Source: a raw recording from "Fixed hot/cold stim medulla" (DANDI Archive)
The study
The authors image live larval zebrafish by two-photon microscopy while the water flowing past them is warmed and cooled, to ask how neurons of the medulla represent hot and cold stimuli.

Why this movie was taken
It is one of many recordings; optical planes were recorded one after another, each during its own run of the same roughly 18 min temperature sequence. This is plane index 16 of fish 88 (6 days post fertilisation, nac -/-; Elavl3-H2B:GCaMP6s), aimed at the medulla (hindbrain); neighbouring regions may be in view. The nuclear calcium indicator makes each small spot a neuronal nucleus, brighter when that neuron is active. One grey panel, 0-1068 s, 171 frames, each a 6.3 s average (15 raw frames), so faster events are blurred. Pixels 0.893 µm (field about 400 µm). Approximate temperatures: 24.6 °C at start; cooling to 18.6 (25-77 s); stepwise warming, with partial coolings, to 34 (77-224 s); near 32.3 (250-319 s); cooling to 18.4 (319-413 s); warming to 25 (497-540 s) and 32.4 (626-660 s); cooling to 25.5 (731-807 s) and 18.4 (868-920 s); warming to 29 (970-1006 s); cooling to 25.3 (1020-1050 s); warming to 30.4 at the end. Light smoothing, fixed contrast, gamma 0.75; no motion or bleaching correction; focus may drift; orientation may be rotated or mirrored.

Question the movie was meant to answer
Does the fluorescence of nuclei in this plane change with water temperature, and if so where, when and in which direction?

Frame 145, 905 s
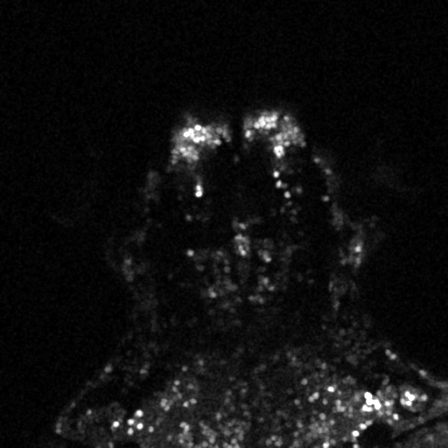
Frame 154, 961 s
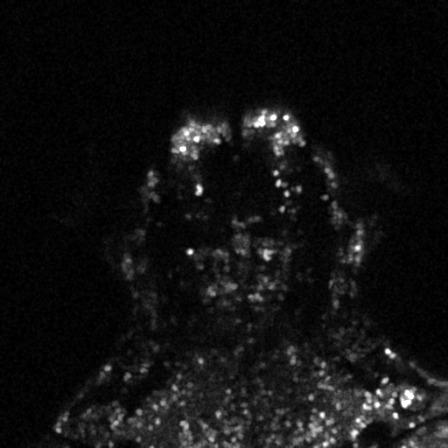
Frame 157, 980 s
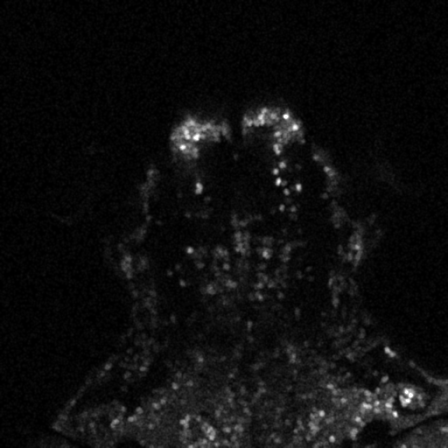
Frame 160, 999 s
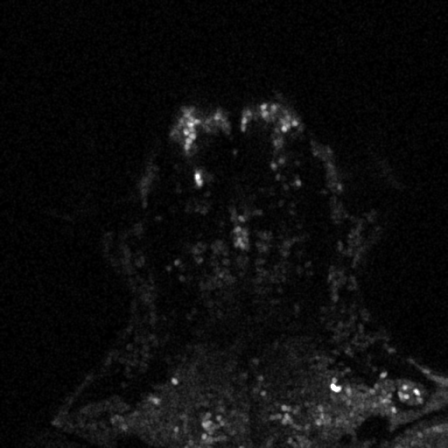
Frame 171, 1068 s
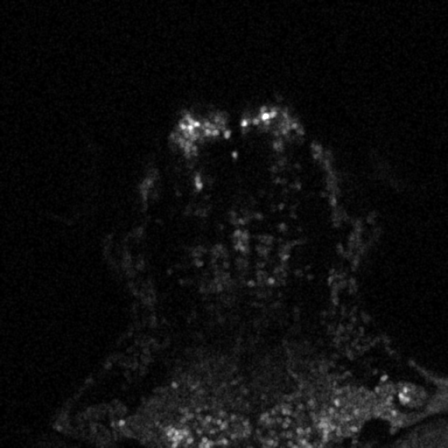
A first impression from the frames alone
Two warmings of similar steepness give opposite results: little burst from 18 to 29 °C, a strong one from 25 to 30 °C. The stated temperatures give about 0.29 °C/s for both 970-1006 s and the final warming, so warming rate is nearly matched. At 999-1005 s the wide zone beside the midline stays nearly silent. At 1068 s many of its nuclei light up within about 18 s of warming onset, as they did at 151, 207-220 and 641-653 s. Rate alone therefore cannot drive these cells. Inference: either they have a sharp threshold near 29-30 °C, or recent deep cold suppresses them. The plane barely moves at 1068 s, so drift is a weak explanation there. The final response rests on essentially one frame.

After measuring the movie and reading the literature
Warming after deep cold does not silence heat neurons
In a young zebrafish, 15 of 33 neurons that flare when water warms also responded when warming began from deep cold, against 22 of 33 in a later warming that started mild and ended hotter, so the reported silence is really a smaller response whose cause cannot be settled here.

The tests that would decide the cause cannot be run here: equal warmings from different starts, a tail or motor-nerve record, and a z-stack. The best encoding rule I tried also failed part of its own test. What follows is therefore mainly a correction of the observation.

The first reader saw heat nuclei flare at about 151, 210, 650 and 1068 s but stay nearly silent when the bath warmed from 18 to 29 °C. They were not silent. Of 33 broad-zone nuclei chosen from the earlier flares and free of leftover cold activity, 15 were active at 999-1012 s and 22 at 1068 s; 12 were active in both. Quiet windows measured the same way gave 0 or 1 of 33. The mean rose from -0.07 at 987 s to 0.83 at 1006 s and fell back by 1050 s. With local background removed, the two responses were 0.72 and 0.88, and 15 against 19 nuclei. What the first ramp lacked most was the haze and wide recruitment seen at 1068 s.

The ramps are unequal: 0.36 °C/s ending at 28.9 °C, against 0.28 °C/s ending at 30.4 °C. The faster one gave the smaller response here, and a rate-only rule predicted held-out time courses badly in 6 of 6 movies. The reader is right that rate alone is not enough. A rule combining rate with a threshold near 26 °C predicted the two amplitudes here, 0.51 and 1.25 against 0.43 and 1.18. It gave the right direction in only 3 of 6 movies, however, and predicted near-equal activity at 28.7 °C where 0.57 and 0.12 were seen. I keep it only as a likely direction. A sharp 29-30 °C threshold for the group is unlikely, since all four planes of this fish rose in the frame near 27.5 °C.

Of five other movies, only plane 13 clearly repeats the asymmetry. Plane 9 of the same fish does not, and there brain-wide brightening with distorted nuclei, perhaps a struggle, falls within the first ramp. Three movies have too few heat nuclei or too cool a ramp.

Could processing have made this? Averaging over 6.3 s cannot create a response lasting several frames in the first ramp, nor does the display scale. But the excerpt ends during the final response, which is one averaged frame, so its true size is unknown. The plane also moved up to 5 pixels during the first ramp, and a depth change could have hidden cells.

No source paper was found. Mouse cortex shows warm responses tied to absolute temperature (PMC9946826). Little is left as new.

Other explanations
1. Motor or brain-wide state, about 25%. FOR: background and whole-tissue brightness rise with the single-frame surges (whole tissue +0.20 at 163 s, +0.16 at 220 s, +0.07 at 1068 s; -0.02 to -0.06 at 999-1012 s), and plane 9 has a whole-tissue surge (+0.41) with distorted nuclei within A, where the A deficit is absent. AGAINST: heat-cell and tissue signals correlate 0.57 here but 0.08 in plane 13, which shows the asymmetry. Needed test, tail or motor-nerve record: cannot be run.
2. Deep cold holds back part of the population, about 12%. FOR: 10 B-only against 3 A-only of 33 (not a secure difference), and the missing breadth in A. AGAINST: at 28.7 °C A exceeds B in the three large fish 88 planes (differences 0.58, 0.73, 1.22), but that comparison favours A, which has had longer since warming began; plane 9 shows no deficit. Needed test, equal ramps from different starts to one end: not in this protocol.
3. Depth shift during A, about 15%. Image correlation in A (0.87-0.89) was like earlier bursts, but the y shift was the largest and registration cannot restore depth. Needed test, a z-stack: not available.
4. Sharp threshold at 29-30 °C as the general rule, about 3%. Against: all four fish 88 planes rise in the frame near 27.5 °C (means 0.50-1.00). Some individual cells could have such a threshold.
Remainder: trial variation or something else.

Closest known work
PMC9946826, opened at passages, not in full: mouse insular cortex, where warm responses depend on absolute temperature and often appear only once the target reaches 34 °C, whatever the starting temperature. Same: end temperature matters for warm responses. Different: mouse cortex, largely sustained warm responses and controlled steps; here fish, transient responses, confounded ramps. Left as new: only the description of uneven responses to two ramps in one plane; no new principle is shown. Larval zebrafish heat-imaging studies (Haesemeyer and colleagues) are recalled, not found or opened.

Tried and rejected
Whole heat-selected group of 63: inflated by decaying cold activity (0.80 at 980-987 s), so 33 cold-free nuclei were used. Peak of four A frames minus one B frame: -0.18 (CI -0.48 to 0.10), but unequal frame numbers favour A; mean of three A frames minus B is -0.65. Absolute, rate, joint, adaptation and partial-adaptation rules: none predicts all movies. My first draft said the joint rule made cold memory unnecessary, and that these cells barely answer warmings ending at 25 °C: both withdrawn; in those warmings leftover cold signal hides any small response. Shift-jump as motion proxy: probable filter edge effect at frame 171.

